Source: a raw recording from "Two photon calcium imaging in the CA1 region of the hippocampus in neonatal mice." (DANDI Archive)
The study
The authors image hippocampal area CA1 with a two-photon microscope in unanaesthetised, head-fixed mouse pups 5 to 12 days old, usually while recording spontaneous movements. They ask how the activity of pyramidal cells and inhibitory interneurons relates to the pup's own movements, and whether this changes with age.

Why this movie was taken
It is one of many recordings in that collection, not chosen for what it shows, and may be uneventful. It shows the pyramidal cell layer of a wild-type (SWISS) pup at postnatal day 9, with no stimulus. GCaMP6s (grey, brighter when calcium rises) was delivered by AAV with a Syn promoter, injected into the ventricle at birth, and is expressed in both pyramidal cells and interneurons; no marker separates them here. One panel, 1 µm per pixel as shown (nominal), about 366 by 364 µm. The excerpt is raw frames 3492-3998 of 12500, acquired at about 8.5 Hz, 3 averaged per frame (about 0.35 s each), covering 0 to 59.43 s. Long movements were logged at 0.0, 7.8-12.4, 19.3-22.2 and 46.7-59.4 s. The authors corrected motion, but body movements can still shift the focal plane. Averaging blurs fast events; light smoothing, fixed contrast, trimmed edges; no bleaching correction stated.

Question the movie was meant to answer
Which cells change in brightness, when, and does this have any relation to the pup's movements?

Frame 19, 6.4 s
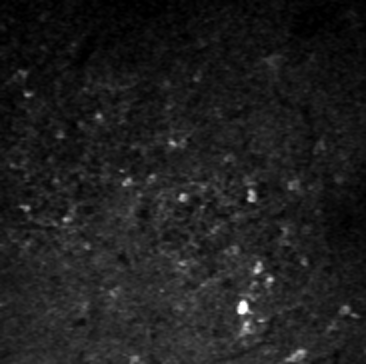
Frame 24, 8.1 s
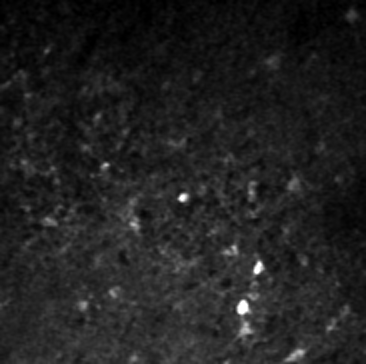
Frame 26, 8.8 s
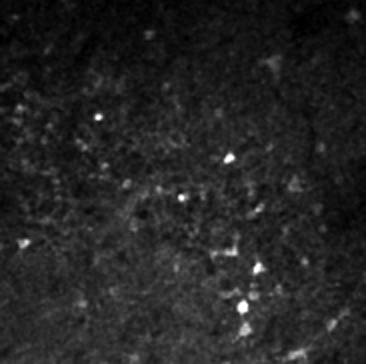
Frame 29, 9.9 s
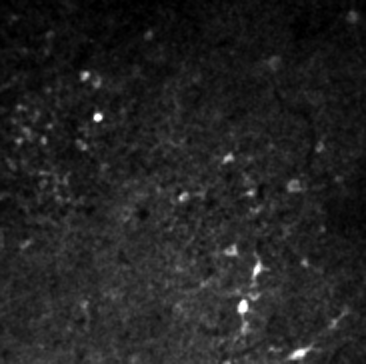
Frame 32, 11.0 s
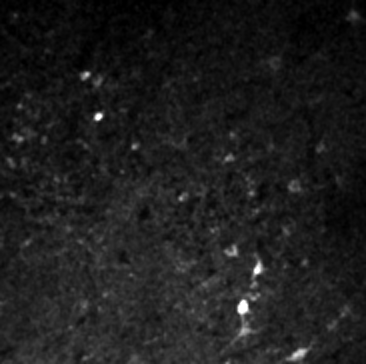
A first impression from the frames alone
A distant two-cell partnership may recur more often than noted, including weaker events at about 3 s and 42.5 s. Frames: the two somata brighten together at about 8.5, 19.8-20.2, 33.3-34.0 and 47.4 s. The sheets suggest two weaker joint appearances: at 3.2 s the soma above the centre lights while the upper-left one becomes clearer than at 1.4 s, and at 42.5 s both are faintly visible in the softened frame. The partner usually fades within 1-2 s, while the upper-left soma can last 3-4 s. Inference: different durations argue against a single focal shift producing both. A shared long-range input, such as twitch or startle feedback, or membership of one assembly would fit. The 33.3 and 42.5 s events coincide with brief image smearing, so all strong events may be locked to body motion, logged or not.

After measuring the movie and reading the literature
Two distant hippocampal cells repeatedly brighten together
In one minute from a 9-day-old mouse pup, two brain cells about 140 µm apart brightened together five times, three times just after a recorded movement began; two other cells joined them at most of these moments, so they look like part of a small movement-responsive set and not a private pair, although the cause was not tested.

What could not be tested comes first. Movement at 33.3 and 42.4 s was not logged, the cells' types are unknown, and only 507 of 12500 raw frames are here. So the cause is inferred.

What is seen is firm. In a P9 pup, two CA1 cells about 140 µm apart rise together within one 0.35 s frame at five times: 8.5, 19.8, 33.25, 42.45 and 47.4 s. All five of the upper-left cell's clear rises have a partner rise; three of the partner's eight do not, including the one near 3 s. The strict detector matches four of four onsets, against at most two after shifting.

They are not a private pair. Of 287 spots, four rise at four or more of the six proposed times. Leaving out the two cells that defined those times, two remain, against a shifted maximum of one.

Movement is the best shared cause, at about 70%. All three usable logged onsets are followed by rises in all four cells; seven cells in all do this, against at most two by chance. Image smear accompanies all five clear events. Against this, eight of thirteen smears evoke nothing in the pair, and selecting times from all smears does not single these cells out. My earlier, favourable version used a hand-picked subset. The field as a whole shows no significant movement response (p=0.13).

Could the data handling produce it? The movie is a single plane, not a projection. Averaging three frames cannot create joint rises, but it hides any order shorter than 0.35 s. Fixed contrast cannot make cells correlate. The excerpt was not chosen for this, but five events are few. Residual focus shift is the serious artefact: four of six texture-change minima coincide with joint rises. It does not account for all: two minima evoke nothing, texture is ordinary at 42.45 s, the cells decay over one to two and a half seconds, and the partner dims while logged movement continues.

In other movies, cells following at least 75% of logged onsets exceed chance in two of four; not in this pup's second recording, nor in rec_15974702 at that criterion.

The nearest work is the source paper, PMC9363116, which reports movement-activated cells, their proportion by age and interneurons that stay activated past P9. A movement-recruited minority is known in mature CA1, and sensory stimulation can evoke neonatal hippocampal events. What remains is a four-cell example of a known kind of response.

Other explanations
1. Focal-plane shift (about 14%). FOR: of 6 minima in before/after texture similarity, 4 (8.5, 20.5, 34.0, 47.4 s) coincide with joint rises, and all strong events have smear. AGAINST: 2 of 6 minima (39.3, 53.4 s) leave both cells flat; similarity at 42.45 s is ordinary (47th percentile) and at 33.25 s unremarkable (28th), though a minimum follows at 34.0 s; shifts are ≤0.4 px (lateral only); A and faintly B are visible beforehand; decays of 1.1–2.5 s; B falls by 51 s while logged movement lasts to 59 s. Population activity itself changes texture, so the test cannot separate the two fully. Z-shifts may modulate amplitude.
2. Spontaneous assembly or population burst unrelated to movement (about 12%). FOR: 8.5 and 33.6 s are population peaks; 2 of 5 events are unlogged. AGAINST: the larger wave at 39–41 s leaves A and B flat.
3. Private pair or direct coupling (about 3%). AGAINST: the other two cells correlate with A and B at 0.67–0.77 with the 8.5 s burst removed; B has 3 of 8 rises without a clear A response. Order within 0.35 s was not testable.
4. Chance or neuropil (about 1%). AGAINST: shift tests, ring subtraction, compact somata.

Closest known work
Nearest: PMC9363116 (opened, passages). Same dataset and phenomenon: CA1 cells activated at movement onset, scattered in space, with a per-mouse proportion of movement-associated cells. Left as new: only the description of four cells in one minute recruited at several of the same moments.
PMC7486410 (opened, passages): in mature CA1, early-born GABA cells are a minority, 9/9 recruited by locomotion. Differs: age, genetic identification, locomotion.
PMC10217913 (opened, passages): somatosensory stimulation evokes early sharp waves with CA1 unit increases in about 33% of trials in P5–6 rats. Differs: rat, electrophysiology, urethane.
PMC7438055 (opened, passages): activity-inference tool tested on mouse pup CA1; does not address this.
PMC4995095 (abstract only): gating of reafference in infant rats, another brain area.

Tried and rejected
- Smear-only selection of event times: with 7 hand-picked dips it picks A, B and (144,195), but with all 13 dips A and B are not special. Rejected as evidence for these cells.
- Lateral displacement: shifts ≤0.4 px; centroids vary by about 1–2 px among bright frames.
- One burst driving the correlation: without 6.7–11 s A–B is still 0.75, rank 11 of 41041.
- Unique pair: 14 far pairs exceed 0.7.
- Field-wide brightening: at the six times 7–36 ROIs rise and 2–36 fall, against 13 and 12 on average; at 42.45 s 36 fall, probably the decay of the 39–41 s wave (inference).
- Overall movement response of the field: not above chance in this movie (12.4% vs 8.2% of cells, p=0.13).
- Three searches found nothing closer.

